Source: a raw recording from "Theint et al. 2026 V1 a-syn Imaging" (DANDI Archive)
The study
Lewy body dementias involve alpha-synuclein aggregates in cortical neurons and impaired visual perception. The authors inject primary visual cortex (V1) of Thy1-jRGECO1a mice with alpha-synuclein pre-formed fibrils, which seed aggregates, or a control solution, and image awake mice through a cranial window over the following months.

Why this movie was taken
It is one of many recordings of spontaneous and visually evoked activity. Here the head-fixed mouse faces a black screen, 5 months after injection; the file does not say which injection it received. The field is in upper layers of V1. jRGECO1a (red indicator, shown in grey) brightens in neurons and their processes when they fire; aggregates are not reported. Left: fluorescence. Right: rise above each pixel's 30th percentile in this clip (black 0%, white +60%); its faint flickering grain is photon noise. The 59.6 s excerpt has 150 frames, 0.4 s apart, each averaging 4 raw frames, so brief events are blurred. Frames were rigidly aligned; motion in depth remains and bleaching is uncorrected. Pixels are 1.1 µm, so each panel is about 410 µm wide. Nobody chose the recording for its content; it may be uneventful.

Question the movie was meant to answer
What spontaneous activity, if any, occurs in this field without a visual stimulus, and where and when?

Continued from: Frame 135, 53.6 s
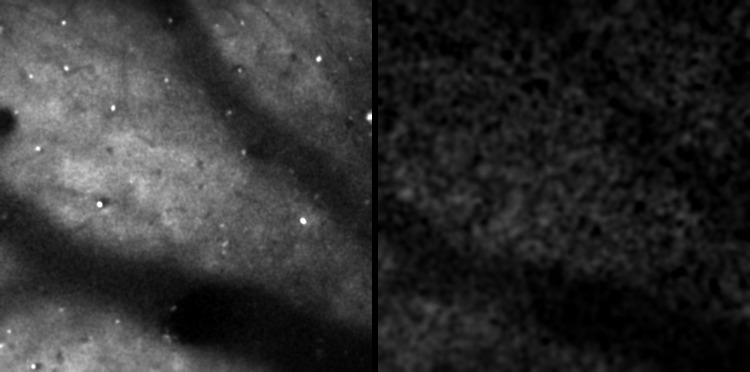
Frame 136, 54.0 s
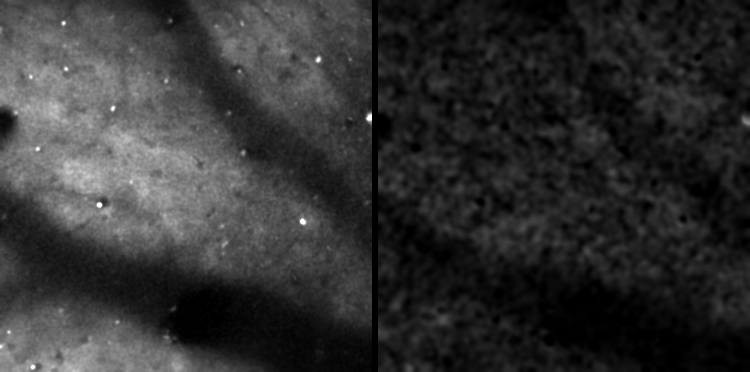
The neuropil's weak calcium rise continues at roughly 5-8%, but its balance shifts within 0.4 s toward tissue around the smaller vessel. Tissue beyond that vessel gains from about 4 to 7% and the far end between the vessels reaches about 8%, while the strip below the larger vessel eases. Axons and dendrites there may be joining the shared firing, but an uneven depth shift could redistribute the signal in the same way.

Displacement very probably contributes. The pattern of fine structure departs from normal in the same direction as at 28-29 s, the brain's sideways position also jumps, and several intense puncta on both sides of the smaller vessel register as dark pits while the one at the field's edge becomes raised on one side. Calcium-insensitive material would fail to rise during firing, but should not itself dim, so these puncta are probably moving slightly out of focus.

The compact spot at the larger vessel's border is gone, leaving it unconfirmed as a dendrite. No individual process or soma clearly fires.

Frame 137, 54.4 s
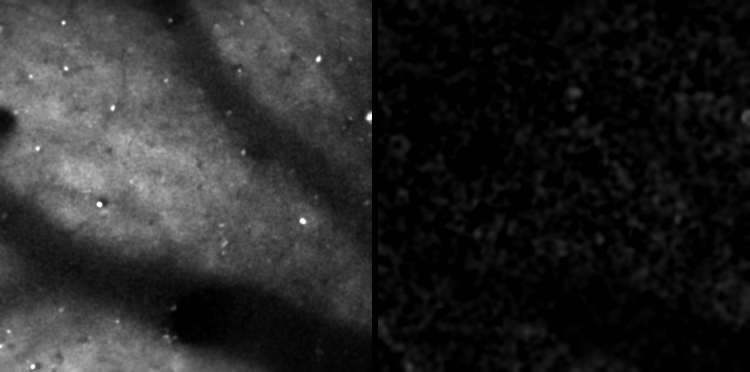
The neuropil loses its broad calcium rise within 0.4 s, returning to baseline everywhere, with 1 to 2% left toward the far end and beyond the smaller vessel. It does not fall below rest. Because the sensor halves in under 0.2 s (PMC6181368), a sudden drop in shared firing could account for the whole loss. The puncta that were dark pits at 54.0 s no longer register that way, although the fine structure has only partly returned to normal, so the tissue moving back probably contributes too. Part of the preceding rise was therefore probably displacement.

Two small spots, about 15 µm apart, stand out weakly at the smaller vessel's near border, away from bright puncta; they could be a short dendrite or a vessel edge that moved. Near the dark disc, a faint ring roughly 20 µm across encloses a dark centre, but it does not rise above the photon noise and is not evidence of a soma. Neither is confirmed as neuronal firing.

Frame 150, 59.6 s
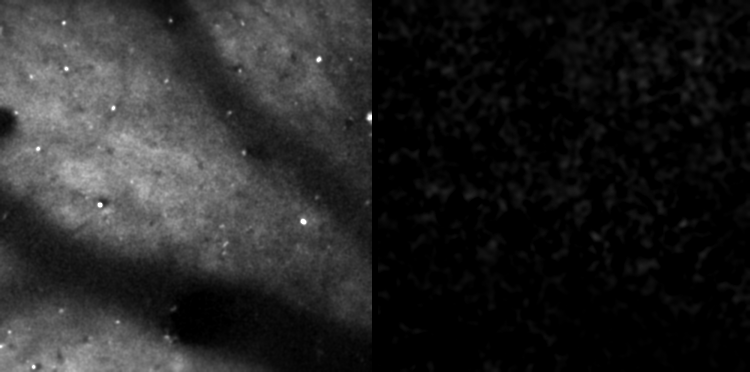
The neuropil goes through two very weak rises and otherwise stays at baseline. At 55.2 s it is up about 2 to 4%, strongest in the middle of the tissue between the vessels. By 56.0 s this has gone on the dark-disc side, and at 56.8 s all tissue is within 1% of baseline. A fainter rise at 58.8 s, reaching about 3% only in the strip below the larger vessel, has gone by 59.6 s. Loosely shared firing of axons and dendrites remains plausible, but changes this small cannot be separated from drift.

At 56.8 s the curved process about 65 µm from the dark disc brightens by about 14% while its surroundings are at rest. This is its third flash in the same place, after 30.4 and 32.8 s, so it is probably a dendrite. The ring and paired spots of 54.4 s do not return.

Over the minute, this field shows recurrent weak neuropil rises, largest near 7 and 28-29 s, and sparse, brief signals that return at a few fixed sites, with no strong field-wide burst. Displacement is clear at 28-30 and 54 s and limits how much of those rises can be called firing, and nothing here reveals the injection.

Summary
Cortical axons and dendrites fill this shallow V1 plane. When they fire, calcium enters and brightens jRGECO1a, which in V1 neurons of these mice loses half its signal in 0.11 to 0.18 s (PMC6181368). The neuropil showed repeated weak rises shared across tissue on all sides of the vessels. The largest reached 9-12%, at 7.2 s and 28.0-29.2 s. Smaller ones, of about 2 to 8%, came near 12-13, 15-17, 21-22, 26, 35-36, 44-45, 47-49, 53-54 and 55 s. Loosely shared firing under recurrent or arousal-related drive probably contributed.

The neuropil also dipped below baseline, by about 2 to 8%, at 3-4, 8.0, 12.0, 19.2, 31.2-31.6 (deepest) and 46.0 s. Fine structure hardly changed during these dips, so lulls in ongoing firing are at least as likely as movement. Displacement was clear instead during the rises at 27.6-30.4 and 53.6-54.4 s. Local signals were sparse but returned at fixed sites, probably dendrites or small somata.

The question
The movie answers partly. Spontaneous activity probably occurs in two forms. The first is weak, broad neuropil rises. The one at 5.6-7.6 s is the clearest, because little displacement accompanied it and intense puncta did not rise with the tissue; the one at 28.0-29.2 s is as large, but the brain was displaced throughout. The light over the vessels rises and falls by a similar fraction, probably as out-of-focus neuropil, so the vessels are not a clean control. The second form is brief local transients of 15-30% between the vessels, at four recurring sites: a spot at 5.6-7.6 and 26.8 s, a bent streak at 9.2-9.6, 47.2 and 48.8 s, a streak beside an intense punctum at 9.6 and 26.8 s, and a curved process near the dark disc at 30.4, 32.8 and 56.8 s. No strong field-wide burst or proven travelling wave appeared. Brief or weak events may be hidden, and nothing here indicates which injection was given.

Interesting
1. Some neuropil rises were followed by dips below baseline within about 1 to 3 s (8.0, 31.6, 37.2, 46.0 s), but those at 47-49 and 53-54 s were not, and the dip at 12.0 s came before a rise. The network may fall quiet after shared firing, or light collection or blood volume may change. I am confident of the dips, not of their cause. Other spontaneous recordings from this mouse and another also show rises and dips of this kind. Pupil, running and vessel-diameter recordings, with a calcium-independent second fluorophore, would separate these.

2. Four small sites flashed two or three times each, with the same place and, where elongated, the same shape. Two of them shared peaks at 9.6 s with a third nearby spot, all within about 55 µm, yet at other times the two fired apart. Branches of one tuft usually fire together in V1 layer 5 neurons (PMC6974354), so these may belong to different cells sharing input. Confidence is fairly high that they are calcium signals, low for their parent cells. Faster volumetric imaging of sparsely labelled neurons could trace them.

3. Intense puncta generally rise less than the surrounding neuropil. They may be lipofuscin or lysosome-trapped indicator, which is known to respond poorly (PMC4846379); confidence is moderate for calcium insensitivity, low for identity. Spectral imaging, then LAMP1 and phosphorylated alpha-synuclein staining of the same tissue alongside control-injected and indicator-free mice, would test this and any link to aggregates.

